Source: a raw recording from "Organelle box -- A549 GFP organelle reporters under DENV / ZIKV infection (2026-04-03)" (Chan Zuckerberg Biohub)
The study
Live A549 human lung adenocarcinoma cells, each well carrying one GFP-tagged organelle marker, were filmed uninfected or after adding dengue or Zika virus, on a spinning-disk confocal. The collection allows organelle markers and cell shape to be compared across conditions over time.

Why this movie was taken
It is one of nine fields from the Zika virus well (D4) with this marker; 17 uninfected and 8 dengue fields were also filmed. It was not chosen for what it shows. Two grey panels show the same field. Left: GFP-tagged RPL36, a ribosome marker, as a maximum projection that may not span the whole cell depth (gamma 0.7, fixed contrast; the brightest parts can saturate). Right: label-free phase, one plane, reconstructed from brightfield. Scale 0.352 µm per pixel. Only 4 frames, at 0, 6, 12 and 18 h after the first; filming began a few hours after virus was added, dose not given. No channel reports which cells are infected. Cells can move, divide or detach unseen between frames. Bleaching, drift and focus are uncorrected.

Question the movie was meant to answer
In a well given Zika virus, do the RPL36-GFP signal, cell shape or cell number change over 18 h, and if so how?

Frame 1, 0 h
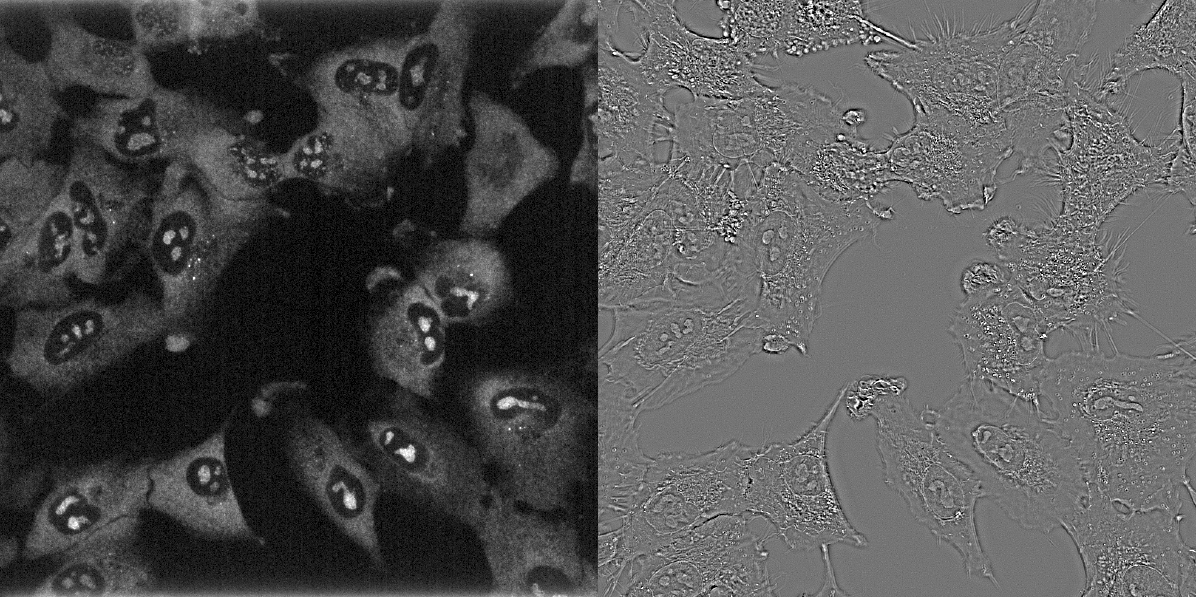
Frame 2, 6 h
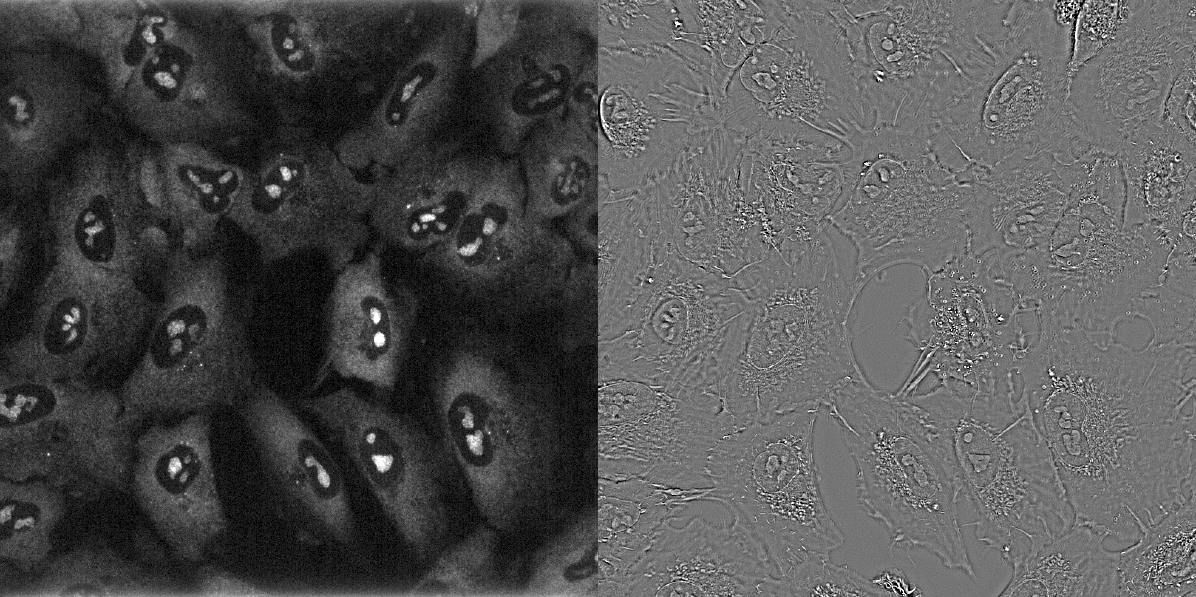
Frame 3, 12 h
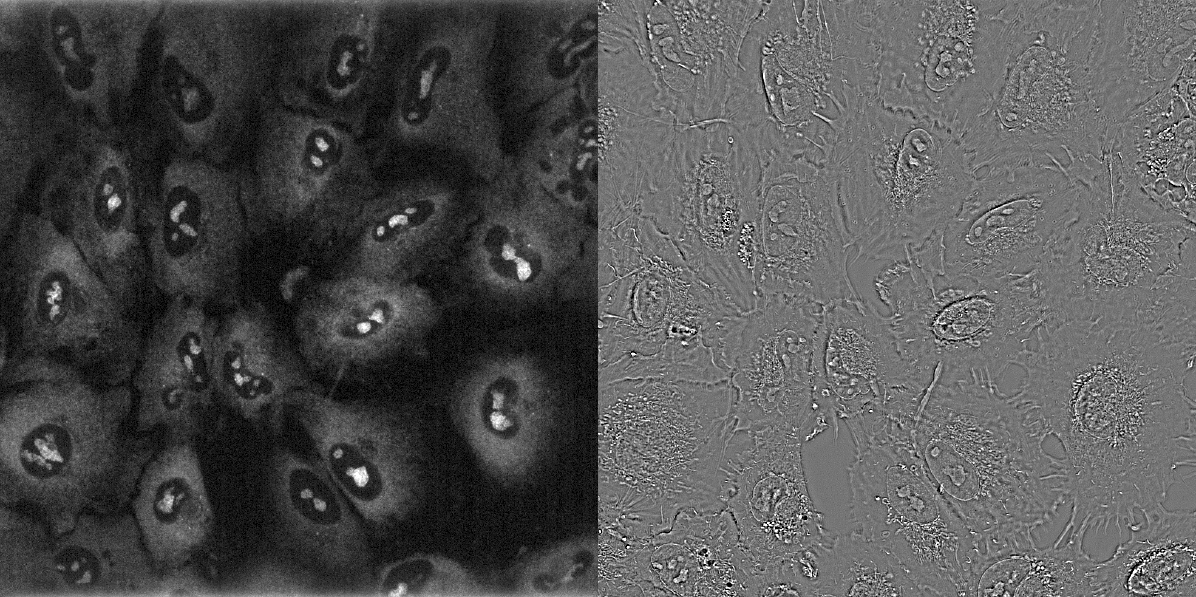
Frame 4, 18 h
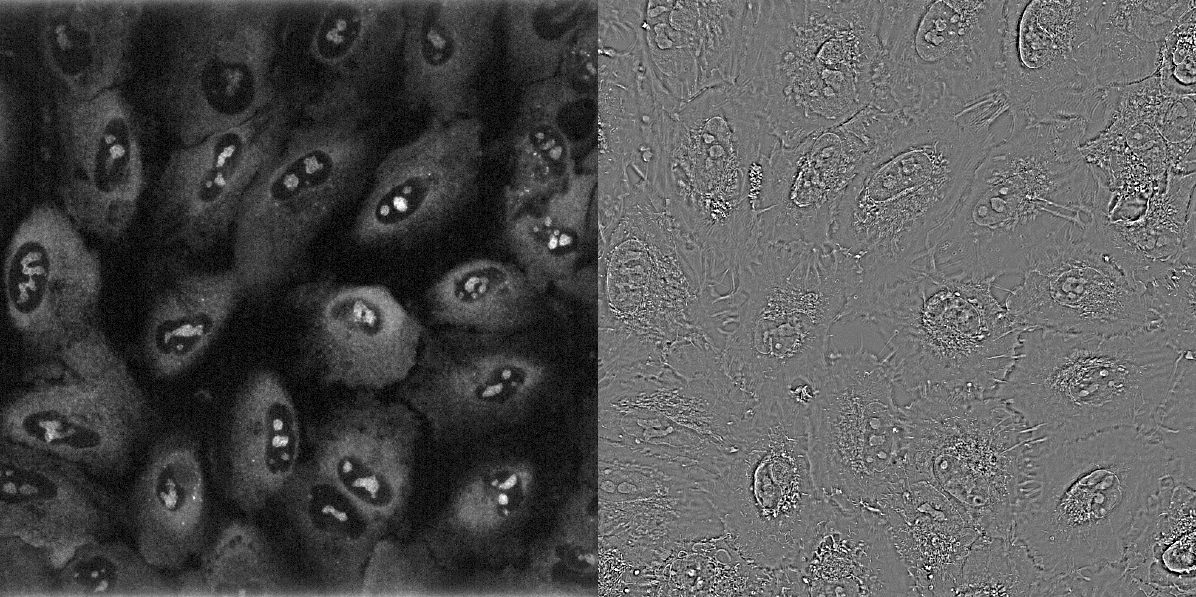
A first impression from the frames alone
Cluster of rounded ribosome-free compartments around a nucleus with normal nucleoli. As the notes record, about six rounded compartments exclude RPL36-GFP and have matching outlines in phase, so they are physical bodies rather than gaps in the label. ER-derived vacuolation is known for Zika. What stands out is that the nucleoli look normal, so if this is a virus effect, cytoplasmic remodelling precedes or occurs without nucleolar breakdown (inference).

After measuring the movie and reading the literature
Ribosome-free bubbles beside a nucleus, Zika well
In a well given Zika virus, one lung cell holds several pockets without ribosome signal, two of them clearly outlined bodies, beside ordinary-looking nucleoli; similar pockets turn up in other fields of that well, but nothing shows that the cells are infected or what the pockets are.

Untested first. Whether this cell was infected, whether the compartments contain DNA, and which membrane bounds them cannot be tested with these channels. The order of vacuolation and nucleolar change cannot be tested with 6 h gaps and no tracked cell.

What is seen. At 12 h, one cell cut by the right edge has several places where RPL36-GFP falls to cell-free background (0.043-0.065, against 0.050 background and 0.111-0.166 cytoplasm). Two of the five measured, 4-5 µm across and just below the nucleus, have smooth interiors and phase outlines that coincide with the GFP contours. Their edge strength is high for one and just below the 90th percentile of random cytoplasm for the other. Two others do not stand out, one is ambiguous, and a sixth may be another nucleus. 'About six' with matching outlines is therefore too strong. A maximum projection would hide rather than create such holes, but it may not span the cell depth, and the phase is one plane.

Nucleoli. Two visible pieces lie in the range of the field, on the low side. One truncated nucleus cannot establish an order of events.

Repeats. Accepted compartments occur in 3 of 3 Zika-well fields, 2 of 2 uninfected fields and 0 of 1 dengue field: 24, 3 and 0 picks from 141 shuffled candidates. Late frames give 20 per 241 nucleolar clusters, 2 per 154 and 0 per 77; clusters of picks occur only in the main field and ZIKV_1. Against a virus reading: it is one well, ZIKV_1 supplies 15 of 24, without it the late figure is 6 per 159, scoring was not fully blind, some picks are nuclear lobes, and raw detector counts are if anything higher in uninfected fields (47 per 241 versus 46 per 154).

What they are. Fluid-filled vacuoles are most likely for the two clear bodies (about 55%, inference), helped by a plain honeycomb of vacuoles in ZIKV_1 at 18 h. Nuclear fragments are the chief rival: GFP cannot separate nucleoplasm from vacuole, and lobed nuclei are seen in uninfected fields too. Border clefts give phase-outlined rounds in an uninfected field.

What is known. Vacuolation in Zika-infected cells is reported for myoblasts (PMC7508361), neural progenitors, and, through citing papers, HeLa cells, fibroblasts and astrocytes. Nucleolar disruption is reported in neural cells. I found no A549 report pairing vacuoles with intact nucleoli, in a limited search; the key paper could not be opened.

Verdict. The observation is partly confirmed, for two bodies in one cell. A Zika cause (about 35%) and any order relative to the nucleolus are untested; if true, it is mainly a new cell type for a known effect.

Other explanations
(1) Micronuclei or lobes of a fragmented nucleus, about 25% for c4/c5, more for other fields. For: GFP as low as nucleoplasm; lobed or multi-compartment nuclei occur, many with a nucleolus per lobe, in ZIKV_2 and in both uninfected fields; the rosettes in ZIKV_1 at 12 h have weak phase outlines. Against: no nucleolus in c4/c5. Test needed: DNA stain or the archive's virtual nucleus channel, not supplied.
(2) Extracellular clefts or holes at cell margins, about 15%. For: c1 and c2 lie near the border, and an uninfected field (uninfected1_8, 12 h, about 420,255) has smooth round phase-outlined shapes within a GFP-dark gap. Against: c4/c5 are enclosed by cytoplasm signal.
(3) Lipid droplets, under 5% (inference): 4-5 µm, smooth interiors, unlike the small bright phase dots.
(4) If vacuoles: swollen ER, endolysosomes and macropinosomes are not separable here.
(5) Stress from density, plating or local death unrelated to virus: not excluded with one Zika well.

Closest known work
Nearest opened: PMC7508361 (passages): Zika-infected human myoblasts show paraptosis-like vacuolization with nuclear alterations by EM at 48 h. Same: cytoplasmic vacuoles after Zika. Differs: myoblasts, infection verified, EM. What is left as new: only the A549 setting with ribosome and nucleolus seen in the same cell, from one cell and unverified infection.
PMC9555206 (opened, passages): membrane-bound vacuoles in Zika-infected neural progenitors, seen by 9-16 h and more numerous at 72 h; it summarises earlier vacuolization in HeLa cells, foreskin fibroblasts and astrocytes.
PMC6971992 (opened, passages): review; ER-derived vacuoles in Zika-infected cells.
PMC5470047 (Monel 2017): attempted, not in the open collection; known only through the three above.
PMC5709411 (opened, passages): Zika disrupts nucleoli in neural cells, host cell matters; no A549 in the passages read.
PMC9431523 (opened, passages): Zika in A549 by impedance, decline from about 24 h with rounding; vacuoles not in the passages returned.
PMC5303270, PMC5180086 (abstract openings only): spindle and mitosis defects in Zika-infected cells; bear on the micronucleus rival.

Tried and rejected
Three automatic detectors. The first two caught mostly cell gaps, background and nucleoplasm and did not separate conditions. The third also failed as a raw count: 61 over 3 Zika fields, 61 over 2 uninfected, 15 in dengue; late frames 47, 46 and 5, so per nucleolar cluster the uninfected fields score higher. Only my label-hidden classification separates them, and it was not fully blind. The detector also misses many visible compartments in ZIKV_1. Nucleolar clusters are a rough stand-in for cells (split nucleoli count twice).
Artefacts: mean GFP (47.2-48.2) and phase levels are stable in the main movie, so bleaching or repeated frames do not explain the bodies. A maximum projection cannot create a dark hole inside bright cytoplasm; it tends to hide one. But the projection may not span the cell depth, so a body or a thin place could look emptier than it is, and in projection depth and enclosure are not proved. Phase is a single plane, so missing outlines for c1 and c2 may be focus. Down-scaling and gamma do not affect presence. The right-edge crop truncates the cell. No lineage is claimed.

